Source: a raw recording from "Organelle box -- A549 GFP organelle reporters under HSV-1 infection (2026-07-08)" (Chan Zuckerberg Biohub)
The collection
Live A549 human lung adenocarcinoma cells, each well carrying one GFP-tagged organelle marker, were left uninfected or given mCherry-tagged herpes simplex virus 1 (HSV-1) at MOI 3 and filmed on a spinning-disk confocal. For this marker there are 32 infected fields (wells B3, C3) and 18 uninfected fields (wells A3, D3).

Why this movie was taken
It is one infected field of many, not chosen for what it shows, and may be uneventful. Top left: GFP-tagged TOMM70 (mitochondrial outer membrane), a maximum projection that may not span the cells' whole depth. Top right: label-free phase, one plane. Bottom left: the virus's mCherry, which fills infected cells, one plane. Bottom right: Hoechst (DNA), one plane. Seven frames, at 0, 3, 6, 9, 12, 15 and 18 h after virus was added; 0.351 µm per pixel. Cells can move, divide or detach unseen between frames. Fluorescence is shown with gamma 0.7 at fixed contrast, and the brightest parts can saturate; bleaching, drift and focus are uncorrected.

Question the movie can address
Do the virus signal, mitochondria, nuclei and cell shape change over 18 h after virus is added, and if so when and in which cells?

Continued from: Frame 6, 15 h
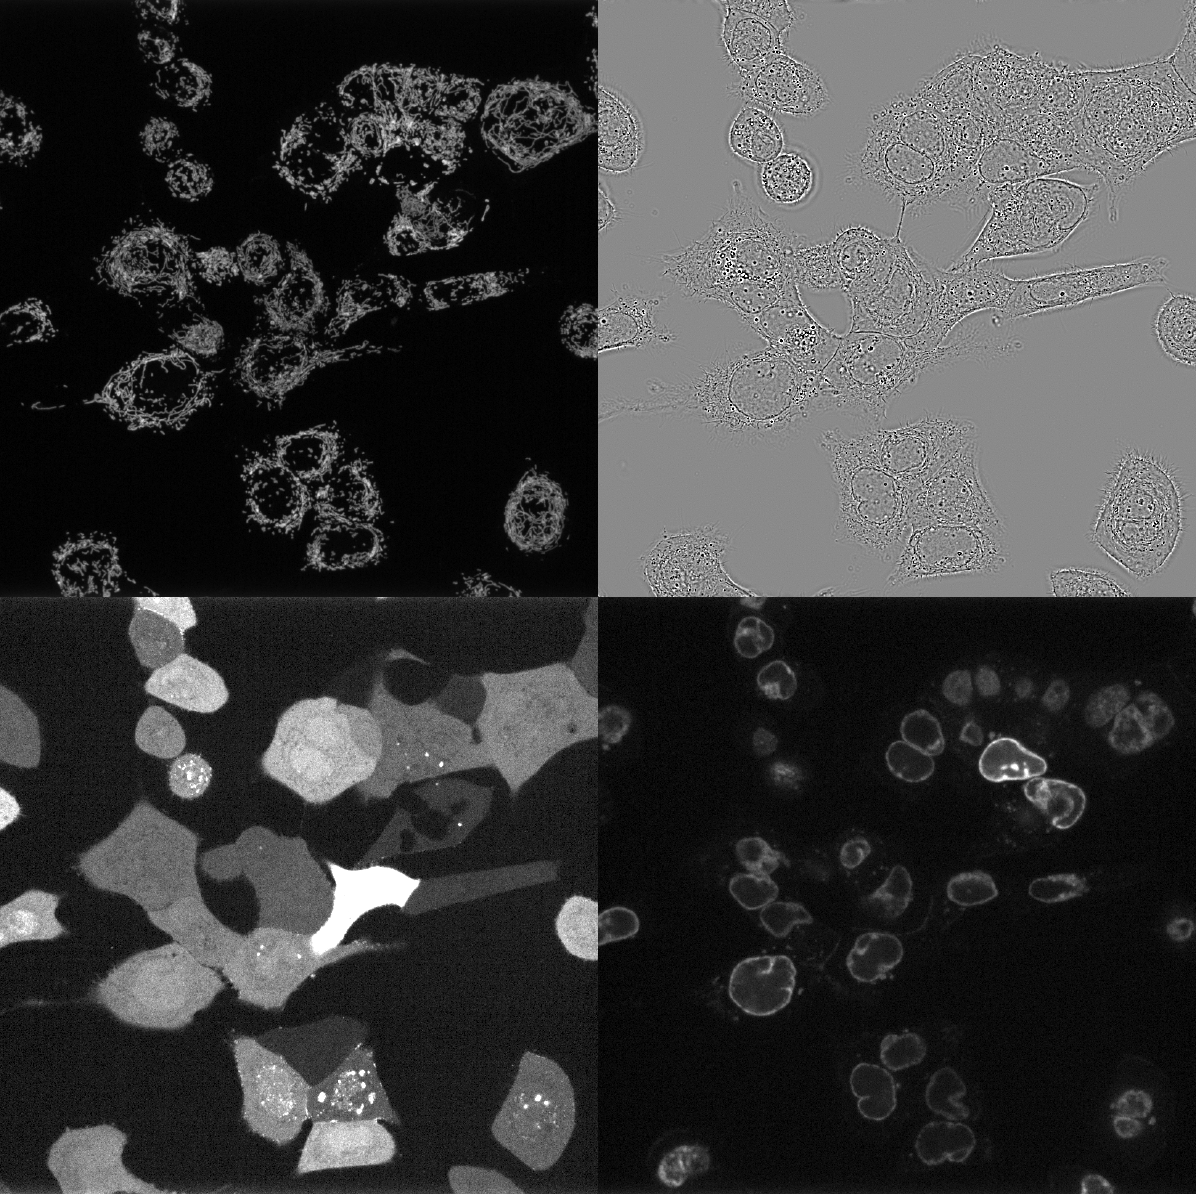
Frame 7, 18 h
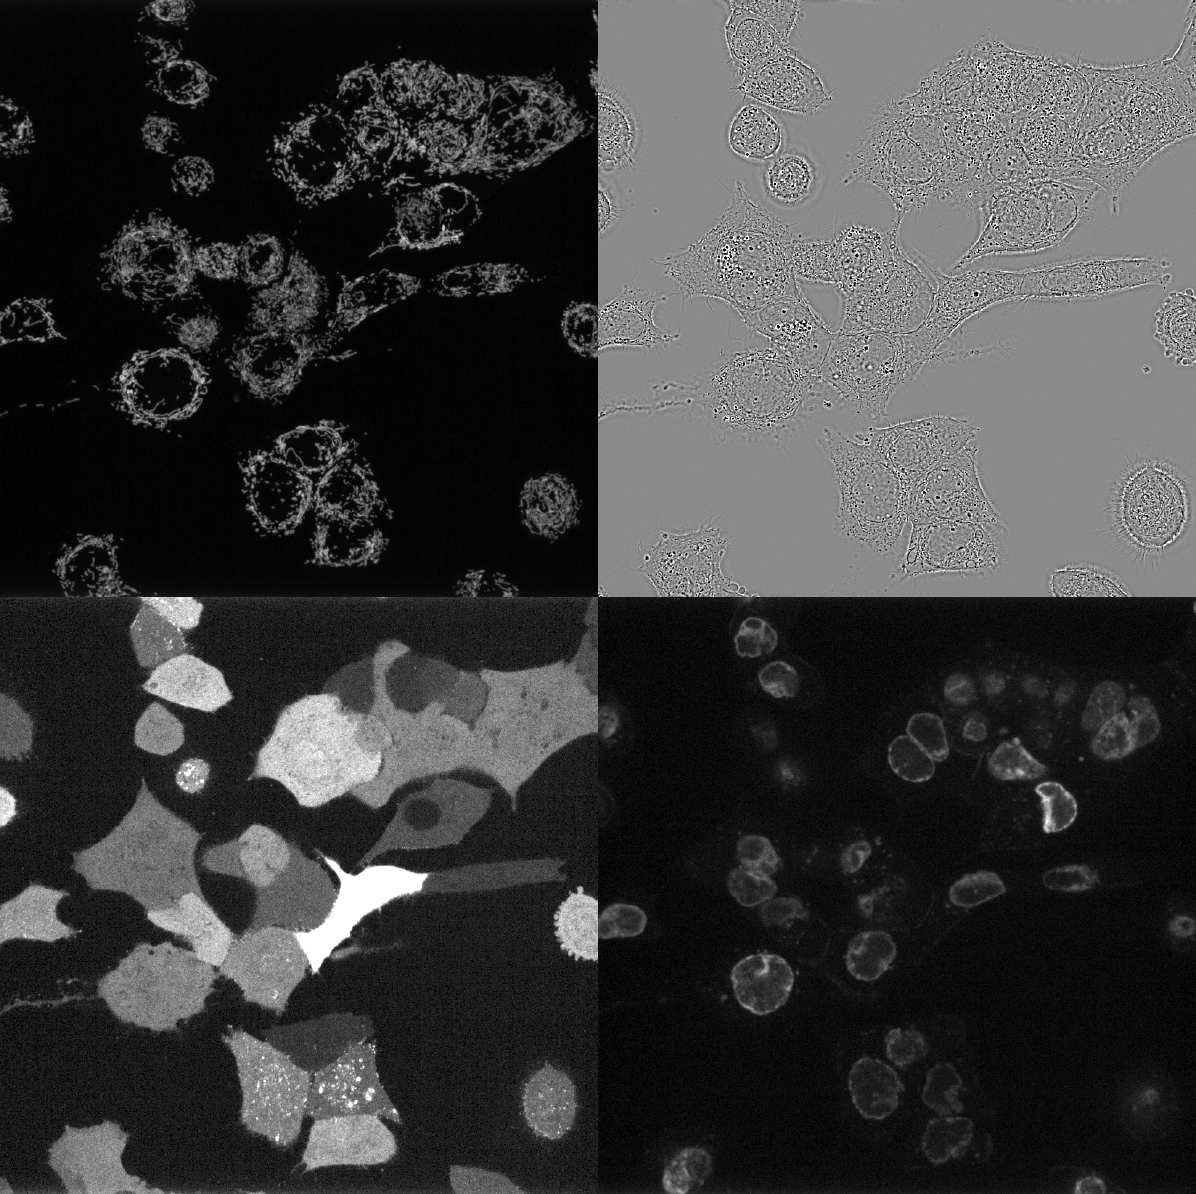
Infected cells are now losing their spread shape, although most remain attached. The large early cell has a scalloped margin and a thin, beaded process, and its mitochondria have contracted into a ring around the nucleus. The right-edge cell's border is knobbly, and the two-nucleus body to the right of the lower group has contracted from about 930 to 520 µm² of mCherry area, with retraction fibres around it. Weakening adhesion and cytoskeletal remodelling probably drive this; it does not establish death.

Fusion also appears to be extending. The mCherry step between the three-nucleus body and the punctate cell on its left has disappeared, both now at the same level with no visible border, as expected if their cytoplasms have joined.

Expression still rises in late cells, most sharply in the large cell's vesicle-rich neighbour (about 1.7-fold) and in an oval cell overlapping its neighbour below the upper cluster (about 2.4-fold). The large cell has dimmed slightly and lost its nuclear excess, so the nuclear accumulation seen at 15 h was not sustained.

In the faint cell below the upper cluster, the dark gaps have given way to one round mCherry-free body about 12 µm across, beside a crescent-shaped nucleus. Dense mitochondria coincide with it, and similar compact mitochondrial bodies were there at 12 and 15 h. This favours an overlapping or engulfed unlabelled neighbour over a vacuole.

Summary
HSV-1 delivers its genome to the nucleus, expresses genes in waves and, in other work, builds replication compartments that merge and displace host chromatin (PMC6832731). Here A549 cells passed through such a course out of step. No mCherry was visible at 0 h. A few cells became positive at 3 h, and expression rose steeply in them by 6 h. It had reached much of the field by 9 h and nearly all of it by 15–18 h. In the large early cell, even chromatin gave way to chambers at 3 h, then a near-continuous cavity with a DNA rim at 6 h. Other nuclei hollowed later, including two main-cluster holdouts that opened between 9 and 12 h and hollowed by 15 h. Between 6 and 9 h at least three groups of neighbours apparently fused into bodies with two or three nuclei, sharing one mCherry level and one mitochondrial network; another cell appears to have joined one by 18 h. Mitochondria stayed threadlike through early expression, and shorter pieces became common in several cells from 9–12 h. By 18 h some cells had retracted, yet most stayed attached. Late positives may be slow starters, progeny infections or fusion partners.

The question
Yes for the virus signal, nuclei and cell organisation; less firmly for mitochondria. mCherry rises cell by cell from 3 h. Nuclear hollowing accompanies infection from 3 h but can precede visible mCherry and does not scale with it. Two uninfected fields show no hollowing. Their nuclei rise by roughly half, with mitotic figures, whereas this field shows no mitosis and no rise, so infected cells appear not to divide. Hoechst falls to about a quarter by 6 h here, against about 0.6–0.9 of its starting value in those controls, so bleaching alone is an unlikely cause. Mitochondrial pieces become fewer by 6 h and then more numerous; two other infected fields show the same dip and rise, while the controls stay nearly flat. TOMM70 also dims more than in the controls (about 40% against 27%). In mouse fibroblasts, mitochondria were longer at 8–12 h (PMC11045090), so the shortening here is not a general rule. Shape loss is clearest at 18 h, although some cells rounded or stretched before their mCherry was obvious.

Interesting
1. Cells apparently fuse. The upper-right body has three nuclei that belonged to separate networks at 6 h, and another infected field of the same well forms a larger multinucleate body. Control cells keep separate networks even where nuclei touch. Cell fusion is rare with most wild-type HSV-1 and is increased by syncytial mutations in gB, gK, UL20 or UL24 (PMC5962101). Confidence is fairly high for shared cytoplasm, low for the cause. Membrane labelling, mixed-colour cells and sequencing of the virus would test it.

2. mCherry level and nuclear hollowing are uncoupled. The stretched cell's nucleus was partly hollow at 9 h without visible mCherry, and the main-cluster holdouts opened while barely positive. Genome number, promoter timing or host repression could differ between cells. I am confident of the mismatch, not the cause. Staining ICP4 and ICP8 in the same cells would test it.

3. A round mCherry-free body about 12 µm across lies beside a crescent-shaped nucleus in the faint cell below the upper cluster at 18 h. Compact mitochondrial bodies were present there from 12 h, suggesting an overlapping or engulfed neighbour; confidence is moderate. Membrane labelling and frequent z-stacks would distinguish them.

4. Only some cells accumulate many mCherry puncta, from 6 h in the lower group, with larger perinuclear bodies in some by 15 h. They could be aggregates, lysosomal mCherry or viral assemblies. Capsid and LAMP1 staining, with FRAP, would help.

